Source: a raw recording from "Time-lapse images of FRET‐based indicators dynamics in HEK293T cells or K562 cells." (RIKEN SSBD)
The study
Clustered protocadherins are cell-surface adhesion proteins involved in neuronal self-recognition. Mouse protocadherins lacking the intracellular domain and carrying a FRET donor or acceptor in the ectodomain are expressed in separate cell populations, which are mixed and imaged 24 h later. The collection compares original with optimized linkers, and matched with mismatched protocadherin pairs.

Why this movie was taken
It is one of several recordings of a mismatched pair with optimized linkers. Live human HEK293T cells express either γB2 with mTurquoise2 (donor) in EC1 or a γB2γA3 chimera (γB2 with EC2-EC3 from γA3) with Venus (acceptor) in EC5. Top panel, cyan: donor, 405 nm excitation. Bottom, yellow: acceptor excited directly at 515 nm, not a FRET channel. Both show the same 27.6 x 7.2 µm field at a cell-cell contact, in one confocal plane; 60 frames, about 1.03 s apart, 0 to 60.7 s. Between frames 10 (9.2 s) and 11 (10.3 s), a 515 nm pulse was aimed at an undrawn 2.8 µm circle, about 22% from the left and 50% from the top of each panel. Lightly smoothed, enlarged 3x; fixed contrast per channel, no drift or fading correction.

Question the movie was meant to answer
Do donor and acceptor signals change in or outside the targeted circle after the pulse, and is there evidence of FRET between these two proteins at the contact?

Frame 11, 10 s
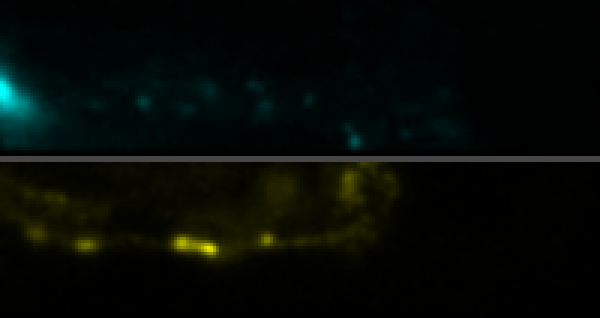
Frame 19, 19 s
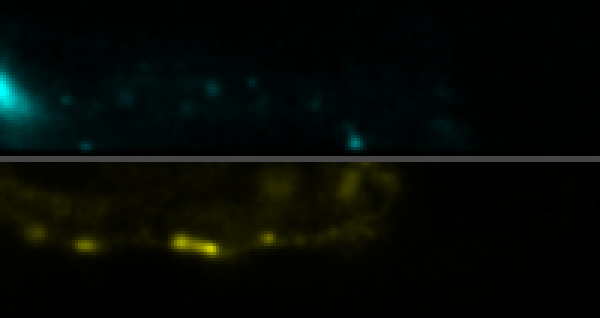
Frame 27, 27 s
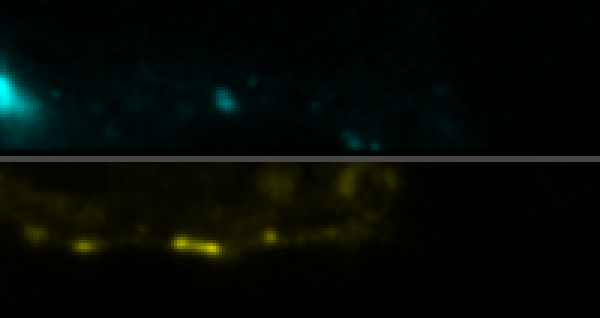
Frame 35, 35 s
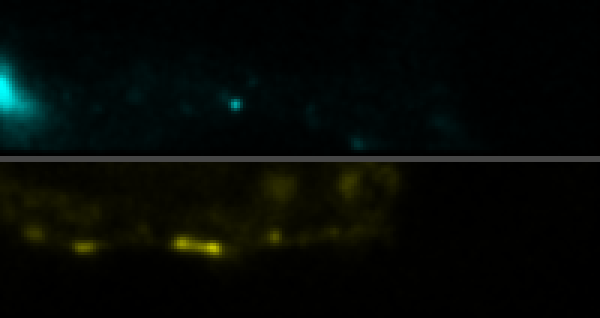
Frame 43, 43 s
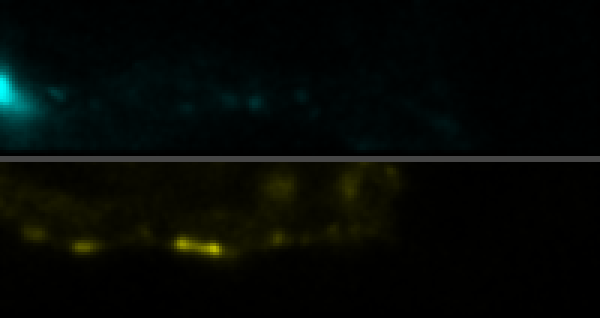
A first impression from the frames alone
The chimera barely exchanges along a contact where strong trans partners are not expected. Seen: the pulse leaves a gap of about 3.5 µm in the Venus line. Its borders stay distinct and the flanking nodes stay in place for about 50 s, while the diffuse Venus just inside regains about a fifth of its loss within 3-4 s (per the notes). Known: membrane proteins without a cytoplasmic anchor usually spread over micrometres within such a time, and clustered protocadherins form cis dimers and can build trans lattices. Inference: this protein has no intracellular domain and faces a mismatched partner, so something else probably holds it, such as cis clusters, homophilic binding to an unseen acceptor cell, or a folded membrane. Imaging bleaching could hide a small recovery.

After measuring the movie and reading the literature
Tailless adhesion protein stays put at cell contacts
After a laser erased the glow from part of a protocadherin-rich line at a cell contact, 80-90% of that glow was still missing about 50 seconds later in 6 of 6 movies, whether the partner proteins matched (2) or not (4); why it stays put was not tested.

What holds the protein was not tested: the movies contain no FRAP of free membrane, no lipid-anchored control and no interface mutant. What is seen is slow exchange.

The pulse cuts a 3.6 µm gap in the bright chimera-Venus line. About 50 s later the gap is 3.9 µm wide and its right border is as sharp as before (sigma 0.222 and 0.219 µm). Simulated spreading at 0.001 µm²/s would have blurred it to 0.32 µm. Background-subtracted gap signal stays at 0.10-0.09 of its starting value, while diffuse Venus inside the cell climbs from 0.39 to 0.86 in the same frames. The reader's observation holds. It is not complete arrest: without background subtraction the gap rises from 0.13 to 0.20, the left border widens somewhat, and a minority refilling within the first second would be missed.

The framing is weaker. In 6 of 6 movies, 80-90% of the bleached signal is unreplaced at the end: 2 of 2 matched and 4 of 4 mismatched, three with chimera-Venus and three with gB2-Venus, one contact each. Recovery after the first frame is 1-9% at the end, with one transient near 12%. Slow exchange is therefore not special to the chimera or to mismatch. In the main movie no donor ridge lies on the patch, so it is poor evidence about a chimera facing gB2. Both colours clearly share a ridge in only 2 of 4 mismatched movies.

Ectodomain assembly is plausible: the chimera aggregates with itself, and tailless gB4 forms ordered arrays at HEK293 contacts. Trapping in a fold or narrow cleft is not excluded.

One result complicates the no-binding reading. In the main movie donor rises at the target by 1.8 units (null maximum 0.76), a paper-style efficiency of 14.7% on a dim donor. The other mismatched movies give 0-6%, matched ones 20-24%. Per unit of Venus lost the rise is 0.025, like two other mismatched movies and below 0.16 in matched ones, so I do not call it FRET, but it is not excluded.

The data are single confocal planes; smoothing and averaging blur borders and cannot sharpen them, while background subtraction could hide recovery, so both versions are reported. The nearest paper is the source, PMC8593154, whose Fig. 2d caption implies a post-bleach Venus trace for matched pairs; the text read does not discuss mobility. New is a measured exchange limit, including mismatched contacts. Tailless E-cadherin has about a 35% immobile fraction at junctions of other cells, a loose contrast.

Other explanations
1) Hidden homophilic binding (same-cell fold or thin process of another Venus cell): about 40% for the main movie, a special case of the best explanation. For: Venus enriched about 5x with no donor ridge there. Against: diffuse Venus on one side only (19-27 vs 2-6). It fits less easily where donor and Venus share a ridge: clear in 190417_07 and 190417_04, weak in 190417_03 (donor peak/sides 3.2, 2.86, 1.65).
2) Geometric trapping (fold, narrow cleft, slow exchange of any membrane protein): about 25%. For: nodular bright patch. Against, weakly: similar gaps on smooth lines in 190415_02 and 190417_04.
3) Imaging bleaching hides recovery: <5%; interior recovery is seen in the same frames.
4) Photodamage or crosslinking by the pulse: about 5%, untested.
5) Weak heterophilic trans binding: about 8% (overlaps with the best explanation). For: in main the donor rises at the target by 1.8 units (null max 0.76 in space, 0.41 in time), giving a paper-style efficiency of 14.7% with a dim donor and 0.21; this goes against a clean "no FRET" reading. The other mismatched movies give 6.1, 0.1 and 5.3%, matched ones 20.5 and 23.7%. Against: rise per unit Venus lost is 0.025 in main and 0.026, 0.003, 0.022 in the other mismatched movies, about 0.16 in matched. A cyan photoproduct of Venus is a possible cause, inferred and untested. These ratios assume comparable display scaling.

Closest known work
Nearest: PMC8593154 (opened), same constructs and movies; Venus in the bleached circle plotted for matched pairs, used for FRET only. Left as new: a measured exchange limit and its presence at mismatched contacts.
PMC11830823 (opened, passages): tailless gB4 accumulates as lines at HEK293 contacts in ordered zigzag arrays; structure only, the words FRAP and photobleach matched no passage.
PMC8901172 (opened, passages): strictly homophilic trans binding, promiscuous and often weak cis binding, lattice model in which a mismatch ends the chain; no mobility passage returned.
PMC4728362 (opened, passages): junction FRAP of E-cadherin mutants lacking any one interaction, tailless included, leaves about a 35% immobile fraction; 31% without EC1 and tail, much of it non-specific trapping. Same kind of test, different cadherin, cells and fitting, so the contrast is loose.
PMC3847041, PMC10544333, PMC4660814 (opened by keyword): no FRAP passage.
No protocadherin FRAP measurement was found in the searches; the index covers titles and abstracts of open papers only.

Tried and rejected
Ratio-to-prebleach border fits failed for the main movie after f40 because nodes shifted; direct edge fits replaced them. Drift, saturation and Venus bleed-through into donor (Venus-only membrane 33 vs donor 2) do not produce the effect. Immobility special to the chimera or to mismatch was rejected: matched contacts behave the same. My earlier wording "at least 90% immobile" is withdrawn: end levels of 0.10-0.21 support 80-90% unreplaced. My earlier statement that donor is bright on the ridge in all three other mismatched movies is narrowed to two clear and one weak.

